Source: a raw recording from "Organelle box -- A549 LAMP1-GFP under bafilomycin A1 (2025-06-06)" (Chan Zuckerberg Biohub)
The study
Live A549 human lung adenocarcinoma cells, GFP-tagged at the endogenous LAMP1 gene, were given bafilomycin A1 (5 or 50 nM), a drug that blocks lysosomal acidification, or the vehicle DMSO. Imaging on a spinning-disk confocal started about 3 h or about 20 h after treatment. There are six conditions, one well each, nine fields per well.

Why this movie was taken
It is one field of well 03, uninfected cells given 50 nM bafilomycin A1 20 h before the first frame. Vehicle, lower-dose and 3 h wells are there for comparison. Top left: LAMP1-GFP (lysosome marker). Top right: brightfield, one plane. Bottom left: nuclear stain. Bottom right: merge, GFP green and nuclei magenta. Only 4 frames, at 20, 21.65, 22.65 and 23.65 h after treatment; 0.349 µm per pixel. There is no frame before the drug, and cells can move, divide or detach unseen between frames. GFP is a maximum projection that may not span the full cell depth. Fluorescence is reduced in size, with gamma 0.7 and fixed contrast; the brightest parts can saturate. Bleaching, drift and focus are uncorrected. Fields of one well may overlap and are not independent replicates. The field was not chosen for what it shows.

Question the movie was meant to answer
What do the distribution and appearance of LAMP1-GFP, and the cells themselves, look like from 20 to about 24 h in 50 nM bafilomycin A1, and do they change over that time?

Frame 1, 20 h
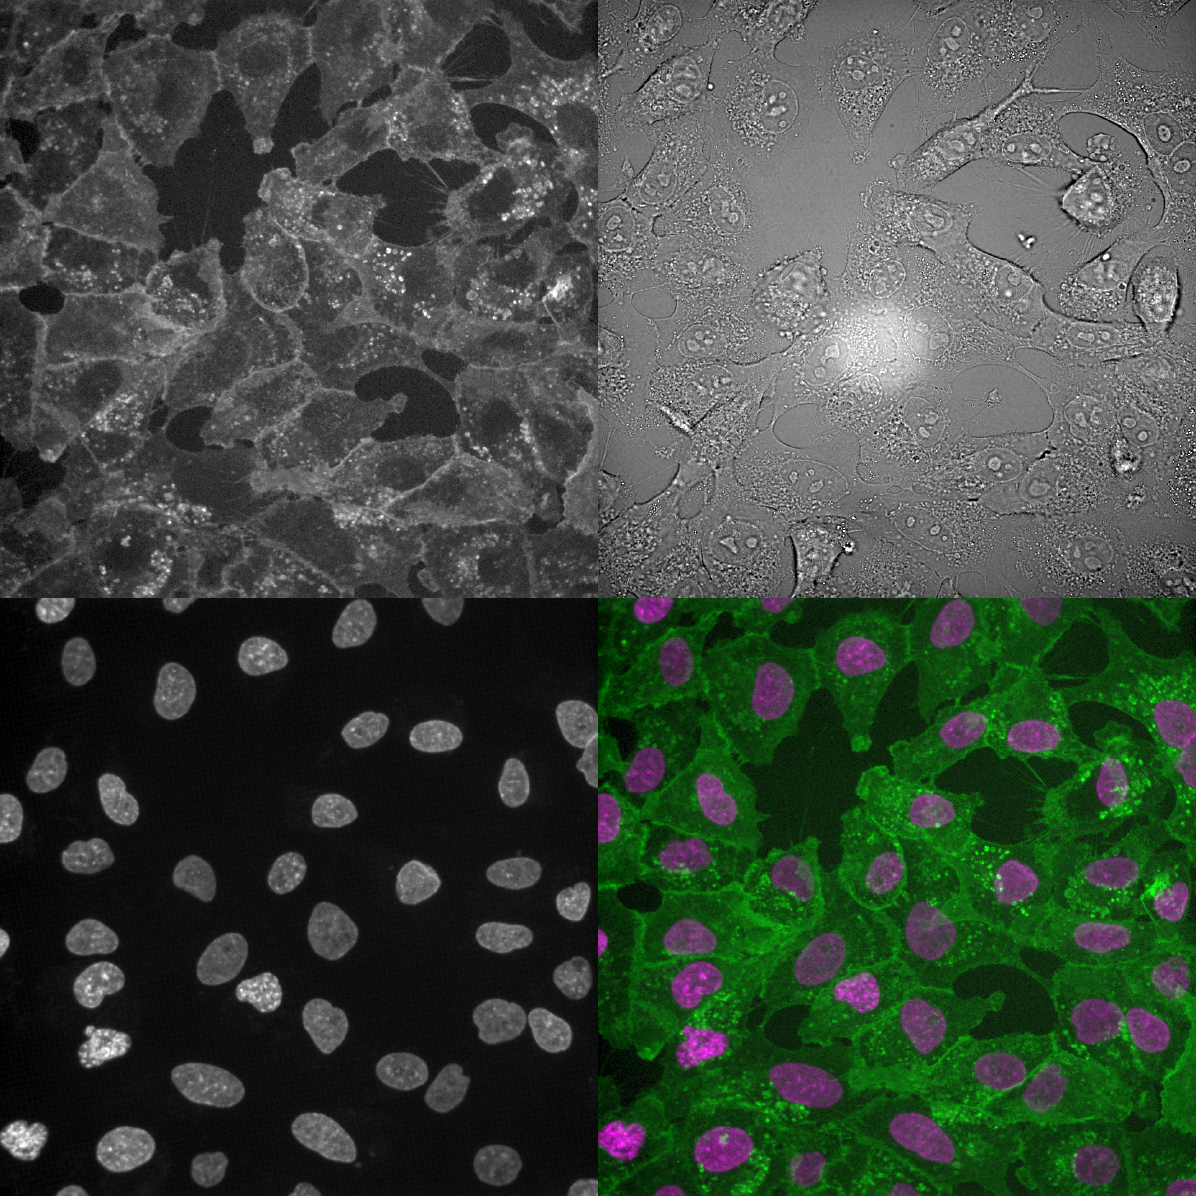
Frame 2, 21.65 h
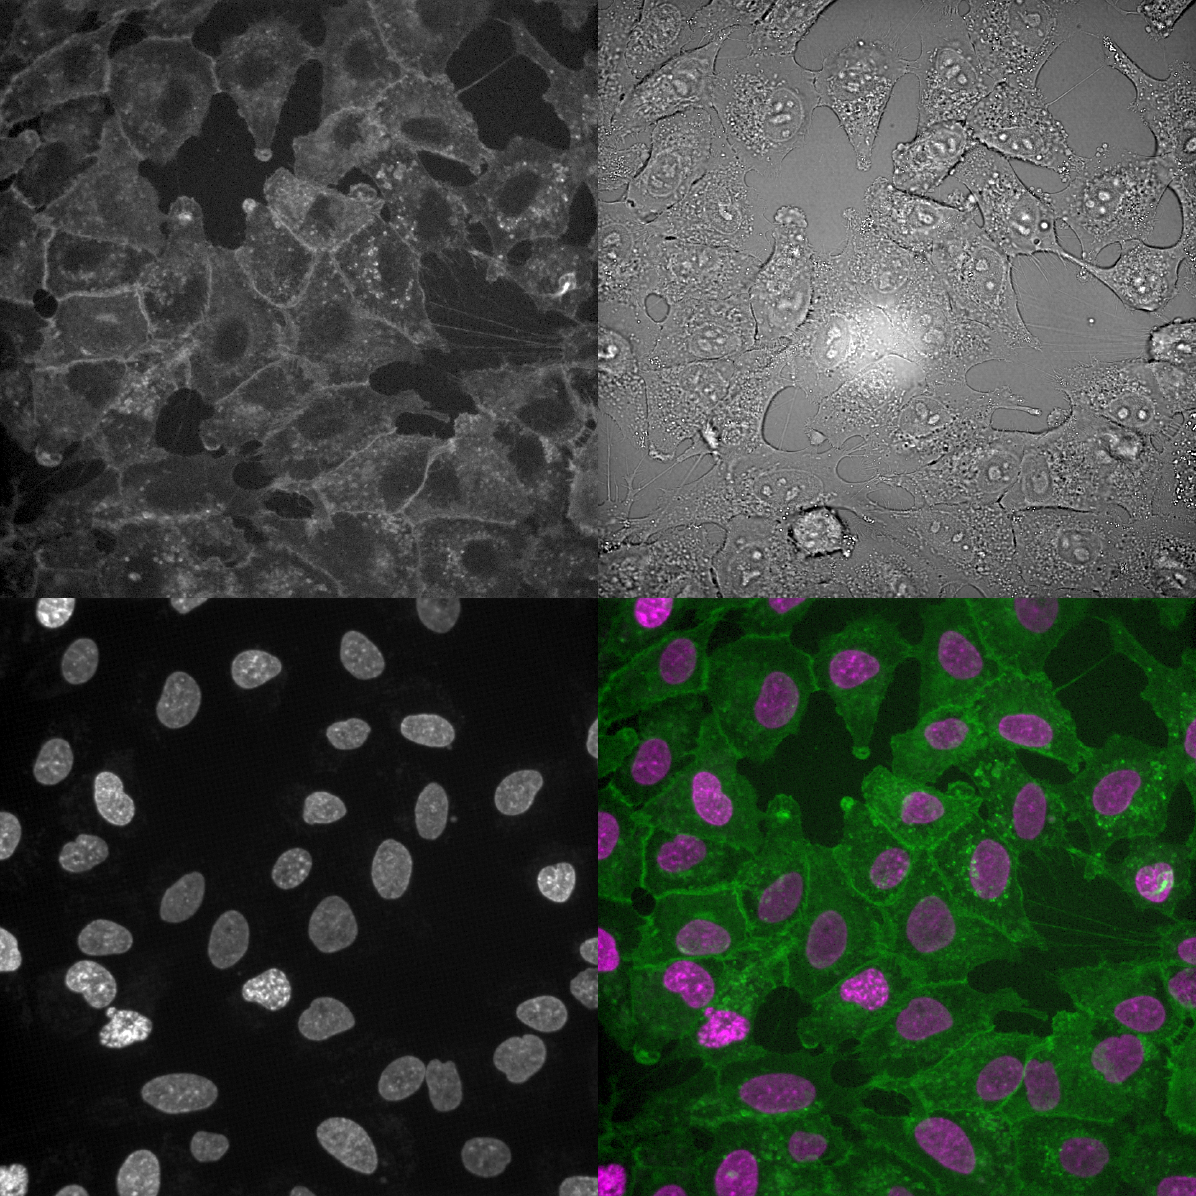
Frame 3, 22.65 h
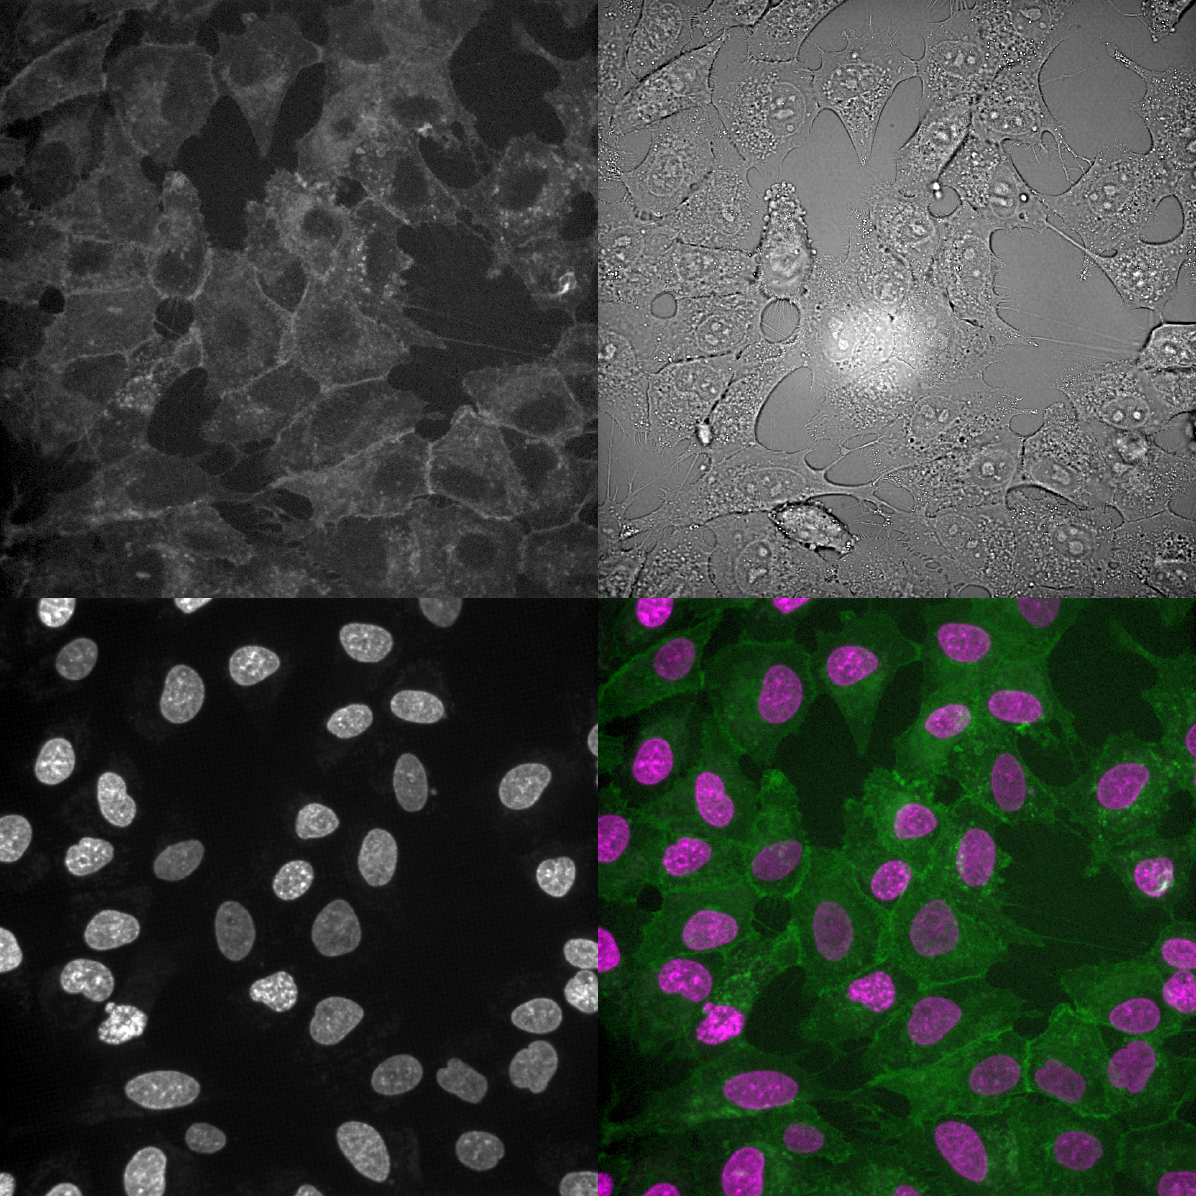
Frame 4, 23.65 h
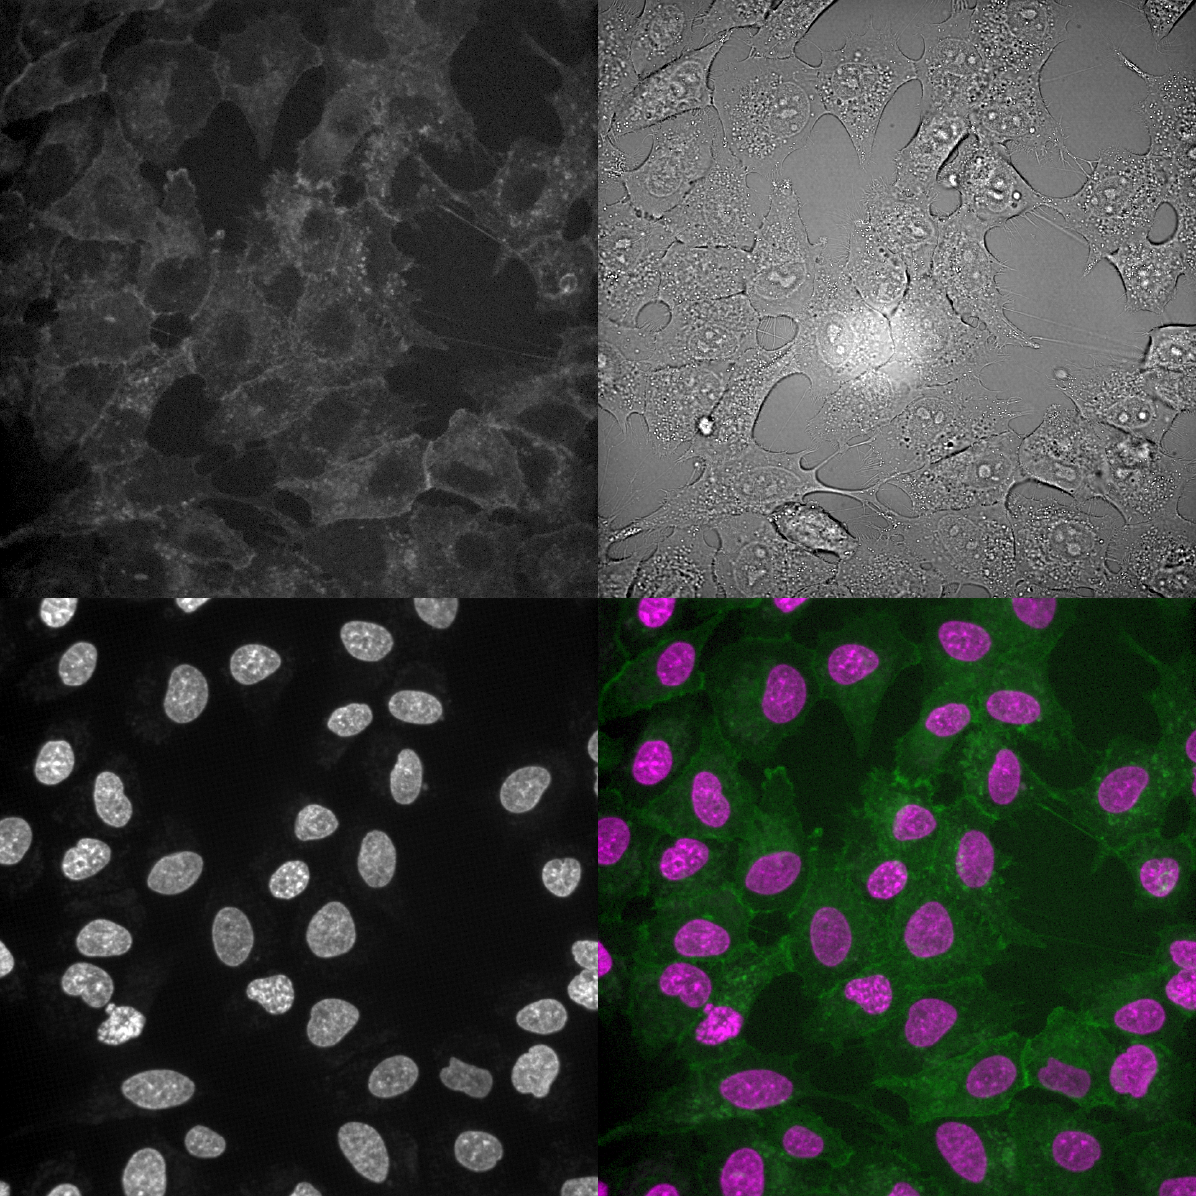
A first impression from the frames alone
A strong LAMP1 pool outlines cell borders after 20 h without acidification. Seen: at 20 h LAMP1 outlines cell contacts and protrusions as a continuous sheet in addition to puncta. From the earlier notes, not these frames: vehicle at 20 h is mainly juxtanuclear, 5 nM is intermediate and 3 h resembles vehicle. Established: much new LAMP1 passes through the plasma membrane before lysosomes. Inference: slowed retrieval or sorting raises its surface level, perhaps helped by lysosome exocytosis earlier than the movie. It is the best candidate drug effect here, but there is one well per condition and density differs.

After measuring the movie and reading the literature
Lysosome protein spreads across cells after long bafilomycin
In the one well given 50 nM bafilomycin for about 20 hours, a tagged lysosome protein normally seen mainly as bright dots also forms a film that outlines cells and their fine fibres; the film is probably, but not provably, on the cell surface.

Two limits come first. Nothing here tests where the diffuse signal sits or what causes it: there is no surface stain, z-stack, uptake assay or replicate well. Every claim covers one well per condition, and the counts cover six fields at frame 1.

What is seen is clear. After about 20 h in 50 nM bafilomycin A1, LAMP1-GFP forms a smooth film over cells, in addition to dots, and outlines contacts, free edges and retraction fibres. By a two-part criterion (bright film, and bright relative to puncta), 22 of 28 cells in this field and 21 of 26 in a sister field qualify, against 0 of 17 in vehicle at 20 h, 0 of 17 at 3 h in 50 nM and 1 of 16 in vehicle at 3 h. Controls carry the same film faintly, so this is more of an existing pool. The rise is 2.4-fold over vehicle at 20 h but only 1.5-1.7-fold over the 3 h wells; part of the change in ratio is dimmer puncta.

Could the projection make it? Not the main difference: all wells are projected alike, free edges of single cells show 30-31 units against 11-14, and gap-adjacent cells keep the contrast. The projection does shape its look. Bright borders are side-on or overlapping membrane, no more enriched over the adjacent film than in controls, so 'a pool at cell contacts' should read 'a pool over the whole cell'. Display gamma was inverted and saturation is 0.03%. Later fading is general, and frames 3-4 are unusable for comparison because vehicle cells round up.

Is it plasma membrane? Probably (about 75%). It is flat to the edges and labels fibres. One measurement counts against: signal over nuclei is 0.53-0.57 of the surroundings, lower than in controls. A maximum projection of separated membranes could give that, but so could vesicles or ER.

Is it the drug? Probably (about 80%): absent at 3 h, partial at 5 nM (7 of 15). Within the 5 nM field, cells split into 11 high and 4 low, the low ones with very bright lysosomes; clonal variation could do the same.

Mechanism is untested. The nearest paper opened, PMC13193097, shows LAMP1 passing through the plasma membrane and recycling back when delivery fails, without using bafilomycin. Bafilomycin slows another cargo in A549 cells (PMC12563051). Slowed sorting is my leading guess (40%), exocytosis next (30%).

The record does not report it. What remains new is a case in live A549 cells with endogenous tagging; the kind of effect is known.

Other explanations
1. Overlapping edges or higher density: under 5% as sole cause. Free edges are 30-31 against 11-14 and gap-adjacent cells 0.35 against 0.10-0.12. Against this dismissal: in DMSO 20 h, ratio rises with neighbours (rho 0.62), but its maximum is 0.23. Overlap and side-on membrane do explain why contacts look like lines.
2. Intracellular haze (ER, small vesicles, cytosolic GFP): about 25% as main cause. For: signal over nucleus only 0.53-0.57 of ring, lower than controls. Against: flat to about 2 µm from free edges, labelled fibres; free GFP should enter nuclei.
3. Lysosome exocytosis: a route to the surface, about 30%, not excluded; no fusion is visible at hourly spacing. A review cites bafilomycin raising vesicle release.
4. More LAMP1 overall: about 15% alone. Total is 1.8 times DMSO 20 h, but near 3 h wells, and puncta are not brighter than there.
5. Loss of acid quenching: about 2%; it would brighten lysosomes, not the neutral surface.
6. Well or light-stress difference: about 20%. One well per condition; DMSO 20 h cells round up by frame 4.

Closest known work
Nearest opened: PMC13193097 (passages read). Newly made LAMP1 travels mostly via the plasma membrane; Arl8b depletion makes it recycle to the surface through Rab11a. Same outcome, different cause: siRNA in HeLa; a text search found no mention of bafilomycin, concanamycin or chloroquine. Left as new: a same-direction redistribution of endogenous LAMP1-GFP in live A549 cells after about 20 h of V-ATPase inhibition, if the film is indeed surface.
PMC13327611 (opened, passages): SARS-CoV-2 VLP infection raises surface LAMP1 without raising total; bafilomycin increases egress. Surface LAMP1 under bafilomycin alone not in the passages returned.
PMC5703614 (opened, passages): V-ATPase inhibitors for 24-48 h increase LAMP1 and endosomal markers and impair recycling in PC-3; no surface LAMP1 in the passages returned.
PMC12563051 (opened, passages): bafilomycin slows EGFR passage through early endosomes in HeLa and A549; different cargo.
PMC7178086 (opened, passages): review; bafilomycin or chloroquine increases vesicle release.
PMC12419843 (opened, passages): surface LAMP1 in senescent cells; different trigger.
Memory lead, not checked: 1980s LEP100 (chicken LAMP1) redistribution in chloroquine. A search was attempted but the quota was used up.

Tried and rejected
- One global background: uneven illumination missed true gaps in controls; replaced by a local minimum background.
- Ridge filter without punctum removal: traced lysosome clusters; replaced by line opening, still imperfect, so ridge counts are not used as evidence.
- Border-specific enrichment: rejected; border/film is not higher with drug.
- Time trend of the border pool: rejected; film and puncta fade together.
- Frames 3-4 for the drug/control contrast: rejected; the ratio rises in controls as cells round and fade.
- '5 nM is simply intermediate': not supported per cell; 11/15 high, 4/15 low.
- Literature searches found no direct surface LAMP1 measurement under bafilomycin alone; open titles and abstracts only.

